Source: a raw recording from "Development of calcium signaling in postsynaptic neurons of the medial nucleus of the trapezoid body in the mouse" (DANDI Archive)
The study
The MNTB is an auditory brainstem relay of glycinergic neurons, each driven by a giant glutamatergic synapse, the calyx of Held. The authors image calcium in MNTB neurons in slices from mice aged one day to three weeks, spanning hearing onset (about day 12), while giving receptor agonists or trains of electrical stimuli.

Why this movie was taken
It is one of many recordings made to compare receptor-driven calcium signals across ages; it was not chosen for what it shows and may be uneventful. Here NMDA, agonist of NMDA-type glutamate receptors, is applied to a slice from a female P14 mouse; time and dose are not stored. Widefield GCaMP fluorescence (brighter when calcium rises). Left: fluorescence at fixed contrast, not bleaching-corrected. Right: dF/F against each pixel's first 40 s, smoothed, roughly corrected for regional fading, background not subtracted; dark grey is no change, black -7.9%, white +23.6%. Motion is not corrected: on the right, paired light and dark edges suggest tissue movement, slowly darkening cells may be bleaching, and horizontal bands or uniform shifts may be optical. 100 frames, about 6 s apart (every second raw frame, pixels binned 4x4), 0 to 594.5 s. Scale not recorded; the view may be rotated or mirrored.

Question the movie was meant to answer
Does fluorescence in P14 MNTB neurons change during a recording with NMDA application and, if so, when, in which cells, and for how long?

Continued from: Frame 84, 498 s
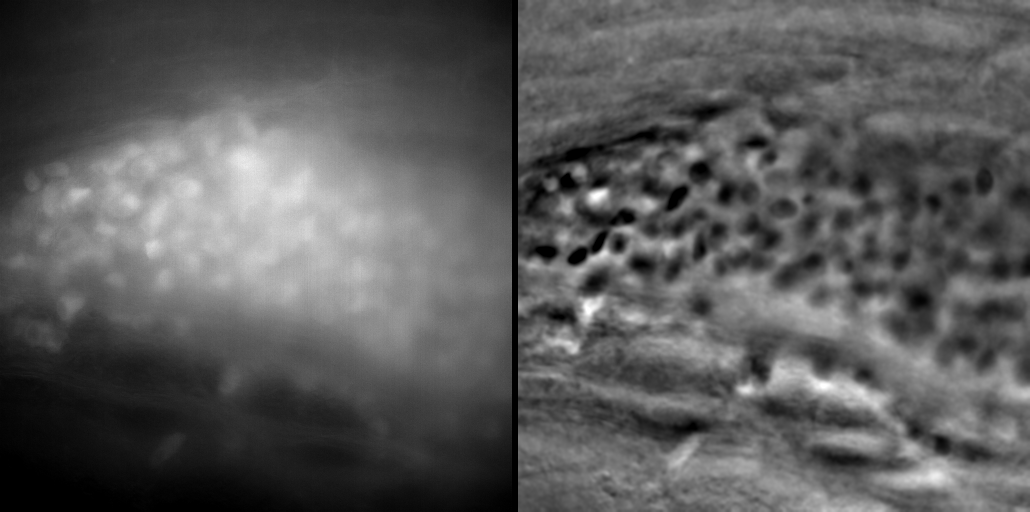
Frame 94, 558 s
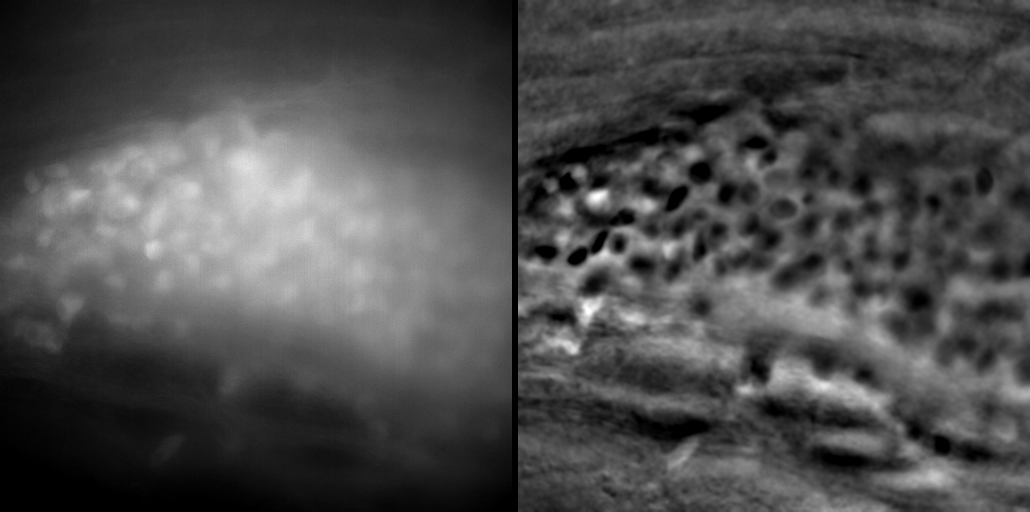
The principal neurons show no new calcium entry over this minute. The nucleus as a whole settles from about 2% to a little over 1% above baseline, and somata followed along the slide lose about one more point. The dark mid-nucleus and broad-end spots and the few bright remnants at the narrow end keep nearly the same pattern, as the slice slides only about another pixel. Calcium clearance may be nearly finished, but somata below their starting signal, through bleaching and lost focus, still cannot tell us their resting calcium.

The step first seen at 552 s is optical: fibre-rich tissue on both sides of the nucleus darkens in strips along the picture's edges while the nucleus between them hardly changes, as in the earlier dips, although this one is still present at 558 s.

The only plausible NMDA response therefore remains the nucleus-wide rise that began around 160 s, with its second hump near 270 s, and no later rise has followed. The lasting patch outside the narrow end still looks more like cells brought into focus than sustained calcium entry.

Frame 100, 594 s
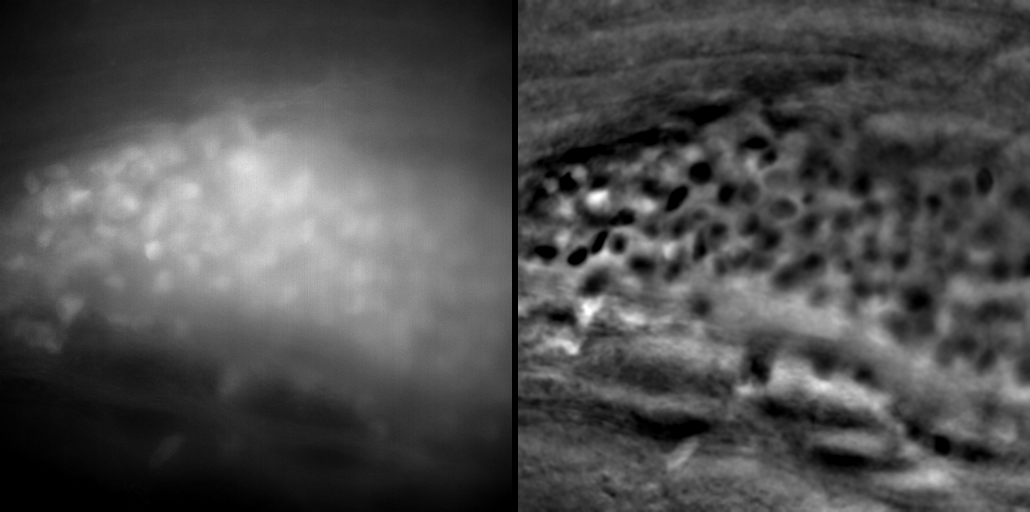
The principal neurons end the recording without any further detectable calcium change. From 558 to 594 s the nucleus as a whole stays about 1% above baseline, no soma brightens or recovers, and the dark and bright spots keep their pattern. Calcium entry and clearance may be back in balance, but somata a few percent below their starting signal cannot confirm a return to rest. The slice still creeps slightly and its earlier displacement, now eleven to fourteen pixels, never reversed.

Across the whole recording, the best candidate for an NMDA response is a slow, nucleus-wide transient. It began around 160 s, a little earlier and more strongly at the narrow end, reached about 7-8% at 204-222 s, sagged by 240 s, rose again to about 8.5% near 270 s, and declined over the following four to five minutes. Every soma that could be followed rose, although out-of-focus light shared between cells means this does not prove that each one responded. The length of the decay stays uncertain because bleaching and focus drift overlap it. So NMDA-driven calcium entry probably persists at P14; without dose, timing, receptor blockers or younger slices, this movie cannot say how much it has changed.

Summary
MNTB principal neurons are glycinergic relay cells, each driven by a calyx of Held. NMDA receptors admit calcium when agonist binds and depolarisation relieves magnesium block; voltage-gated channels can add more, and pumps and mitochondria remove it. GCaMP reports the balance.

From 0 to about 156 s the neurons showed no calcium rise; many somata lost contrast while the nucleus as a whole stayed level, probably through focal drift. At 162-168 s the whole nucleus began to brighten, the narrow end first and the rest about 10-20 s behind. A narrow-end border cluster reached about 13% at 204 s, and the nucleus as a whole about 7-8% at 204-222 s. The signal sagged by 240 s, rose again to about 8.5% near 264-276 s, and then declined slowly to about 1% by 558-594 s. This sequence suits agonist spreading through the slice, with entry later falling below clearance; the second hump followed a sideways jerk of the slice and may be partly mechanical.

From about 162 s the slice slid steadily, by eleven to fourteen pixels in all, and lost focus. Most of the late dark somata are displaced or defocused cells with some bleaching, so they do not show resting calcium.

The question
The movie answers this largely. Fluorescence does change, and a calcium rise across the nucleus is very probable. Total nuclear light rose from a flat baseline, which neither focus change nor a slide of a pixel or two easily explains. Its onset is about 160 s, its maxima near 204-222 s and 264-276 s. Half of the gain remained until about 420 s, and the nuclear signal was close to baseline by the end, so it lasted at least several minutes.

All 78 somata that could be followed rose by a few percent or more, but the light between them rose about as much, so widefield haze hides which neurons responded individually. The border cluster at the narrow end gives the clearest whole-cell gain. Bleaching and defocus blur the end of the response. Another NMDA slice from the same mouse also brightened for minutes, and a DHPG slice from this mouse changed its nucleus by only about 1%, which supports the link to NMDA. Without application time, dose or a blocker it remains an inference.

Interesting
1. Narrow-end neurons rose about 10-20 s before those farther in and more strongly. This could be uneven agonist arrival or a real gradient in receptors or excitability, perhaps along the tonotopic axis, though orientation is unknown. The order is moderately certain, its cause not. Reversing perfusion direction, or puffing NMDA onto single cells with and without magnesium, would test it.

2. A patch outside the nucleus brightened around the same time and later resolved into sharper cells, as did an elongated body farther out. They could be glia or non-MNTB neurons with lasting calcium, but a moving focal plane is more likely. Cell-type labelling, motion-corrected stacks and an NMDA receptor blocker would help.

3. The slice started to slide sideways at about 162 s, with the calcium rise, having barely moved before, although focus had already been drifting. NMDA-driven swelling is possible, but arrival of the drug solution could also move the slice, so my confidence is low. Vehicle controls, a calcium-insensitive volume marker and repeated depth stacks would separate them.

